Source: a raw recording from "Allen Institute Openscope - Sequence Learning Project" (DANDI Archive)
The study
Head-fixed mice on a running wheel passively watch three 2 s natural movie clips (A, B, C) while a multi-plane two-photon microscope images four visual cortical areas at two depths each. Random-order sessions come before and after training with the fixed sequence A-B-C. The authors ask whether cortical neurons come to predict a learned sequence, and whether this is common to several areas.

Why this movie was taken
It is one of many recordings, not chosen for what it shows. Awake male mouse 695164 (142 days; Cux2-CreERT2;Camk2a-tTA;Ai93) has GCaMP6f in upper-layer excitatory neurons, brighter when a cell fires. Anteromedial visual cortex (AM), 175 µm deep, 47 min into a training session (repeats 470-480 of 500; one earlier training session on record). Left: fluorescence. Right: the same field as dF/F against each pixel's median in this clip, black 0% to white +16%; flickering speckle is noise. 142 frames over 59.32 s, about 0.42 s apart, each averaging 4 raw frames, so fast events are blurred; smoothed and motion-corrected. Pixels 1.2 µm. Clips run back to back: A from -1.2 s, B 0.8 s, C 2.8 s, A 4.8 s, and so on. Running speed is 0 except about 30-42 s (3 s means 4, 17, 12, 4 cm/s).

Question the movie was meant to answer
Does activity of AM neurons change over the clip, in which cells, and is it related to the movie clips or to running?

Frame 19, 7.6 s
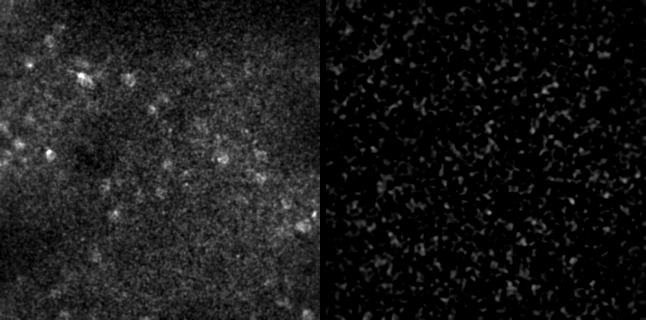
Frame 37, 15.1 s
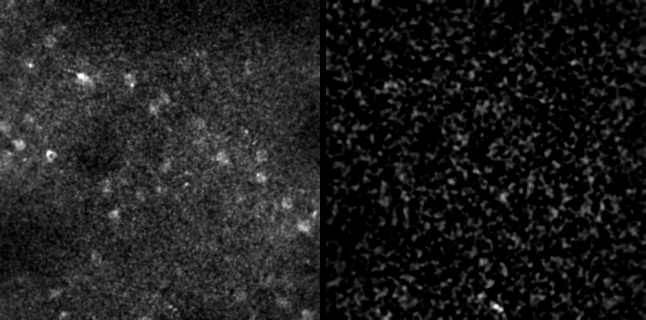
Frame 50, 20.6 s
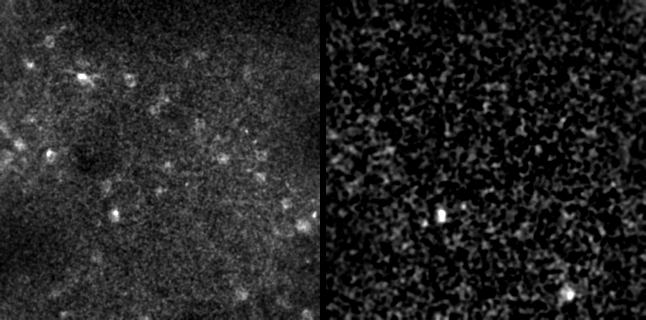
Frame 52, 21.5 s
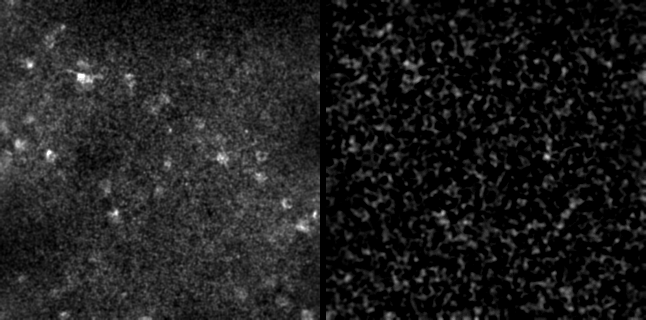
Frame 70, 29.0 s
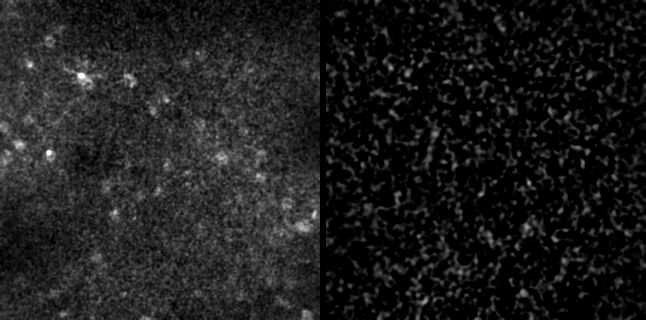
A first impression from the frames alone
One AM neuron fires around the A-to-B change on eight of ten cycles and at no other time. Seen: dF/F is clearly raised at 0.8-1.3, 7.2, 12.6-13.0, 24.8-25.2, 30.3-31.1, 37.0, 48.8-49.2 and 54.7-55.1 s, at most faintly at 18.9 and 42.9 s. It occurs at rest and during running, usually peaking from just before B to 0.5 s into it. My notes record that a cell at this place fired in clip A in two other recordings, in fixed and random order. The roughly 2 s difference is unexplained. Inference: late-A drive, anticipation of B, B onset or a clip-label offset are all possible, because the order never varies here.

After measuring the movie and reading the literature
Clip-A cell looks late; timing labels are suspect
A nerve cell in the mouse visual cortex that seems to fire as movie clip A gives way to clip B is most likely an ordinary clip-A cell, because the pooled clip-locked signal in the rest of this recording also runs about one second later than in two other recordings of the same place, which points to timing labels that are off, although the original timing signal could not be checked.

The decisive check, the photodiode trace or raw timestamps, is not available, so the cause below is inferred.

The observation is real. One soma cut by the left edge brightens by 10-23% in 8 of 10 A-B-C cycles; all 15 frames above threshold fall 1.39-2.46 s after the labelled start of A. The surround is flat, and 5,000 shuffles never match the locking.

Its meaning changes when the soma is followed into two other recordings of this mouse, registered by many neighbours. In the random-order session six days earlier, before training on record, it fires strongly with 6 of 9 fully seen A presentations, whether grey, A, B or C follows, and is quiet once A ends. In the fixed-order session a day later it fires in A again, with bumps near 0.4 and 1.2 s. So it needs neither B nor a learned order: a clip-A cell, in 2 of 2 reference movies.

What remains is lateness. The cell is displaced by 1.0-1.2 s, not two. In one cycle here its two bumps, 0.84 s apart, appear a second later than the same pair in the later session. With the cell and the left 60 pixels removed, the pooled field matches the later session best at +1.0 s (r 0.13; shuffle maximum 0.10). The two references agree with each other near zero, and both give +1.0 s for this movie. The lag holds in 8 of 10 single cycles, in the running cycles, with equal pixel weights, and after dropping the 40% of pixels with the largest signals. Two other animals' fields do not give it.

Against this, the field evidence is pooled and weak in single sites: 15 of 43 sites have a lag of 0.8-1.2 s, just above the shuffle maximum of 14; 8 of 16 tiles agree; two cycles disagree. Most sites barely respond in this movie, and a second candidate cell failed in raw traces. I therefore claim a shared pooled lag, not that every cell is late.

A constant lag with order kept is what an offset between clip labels and frames would give, in the source file or in the excerpt; frame averaging (0.42 s) is too short. A true one-second delay remains at about 4-5%: it would exceed usual visual latency, and it persists while the mouse runs. After subtracting 1.0 s all strong frames lie 0.39-1.46 s into A.

Neither the record nor any paper found discusses it. Brief, fixed-time, variable-gain movie responses are known in V1 (PMC8397750). The result is a warning: check this recording's clip labels before claiming anticipation or B-onset firing from it.

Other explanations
1. Anticipation of B after learning. For: activity starts before labelled B onset in a trained sequence. Against: A-locking before training whatever follows, and A-onset firing a day later in fixed order. About 0.03.
2. B-onset or A-to-B transition cell. Against: B presentations do not drive it in either reference (0 of 2 movies). About 0.03.
3. A real one-second delay of much of the field (rest, arousal, late session). For: the references are from running mice, this excerpt is mostly rest, responses are weaker. Against: the lag is still 1.0 s in the running cycles of this movie (r 0.12), a second is far beyond usual visual latency (established knowledge), and bump spacing is kept in the one cycle that shows it. About 0.05.
4. A different episode within clip A dominates. Against: activity after the labelled end of A has no counterpart in the references; other pixels share the lag. About 0.03.
5. Motion, edge, neuropil or noise. Against: flat surround, soma-shaped signal, p = 0.0002. Below 0.01.
6. Wrong cell identity across sessions. Against: many neighbours register. An overlapping resting soma sits about 10 px away, so the ROIs may be slightly mixed. Does not affect the far-field lag.

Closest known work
Nearest: PMC8397750 (passages read). Mouse V1 cells answer repeated natural movies in brief episodes with fixed timing and gain that varies over weeks. Same: a brief response inside a clip with variable gain across sessions. Differs: V1, not AM; no sequence; fixed timing there makes a real 1 s shift less likely here. What is left as new: no biology, only the suspected label offset in this recording.
PMC8397766 (passages read): gain and loss of single response peaks over sessions in V1; that would not give a common lag.
PMC10849505 (passages read): trained grating sequences in V1, more cells peaking near onset or just before the next transition; nearest to the predictive reading, but A-locking here predates training.
PMC13496207 (passages read): pre-stimulus ramping in naive mice, argued not to be prediction; different stimuli.
PMC10619982, PMC8967903: seen in search only, not opened.

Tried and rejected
Neuropil, edge or motion artefact. Chance locking. A 2 s lag (field r 0.01-0.02 at 2 s). Drift within the excerpt (halves 1.0 and 1.1 s). Lag created by the analysis (other animals give none; but rec_16014635 is a weak control, its own even/odd correlation being 0.06 at the wrong lag). State (running cycles still 1.0 s). Lag from a few bright sites.
Failed: a second site (27,307), lag 0.8 s in averaged profiles, has no event above 3 MAD in this movie, so it is not counted; of the other sites reliable in this movie most do not share the lag. 
Averaging 4 raw frames blurs by 0.42 s and smoothing and dF/F do not move time, so they cannot make 1 s. Excerpting could: matching raw frames to the stimulus clock with a 1 s (about 10 raw frame) error would give exactly this, and I cannot tell whether such an error lies in the source file or in the excerpt. This session has 39985 raw frames against 39974-39975 in its neighbours (captions): only a lead.

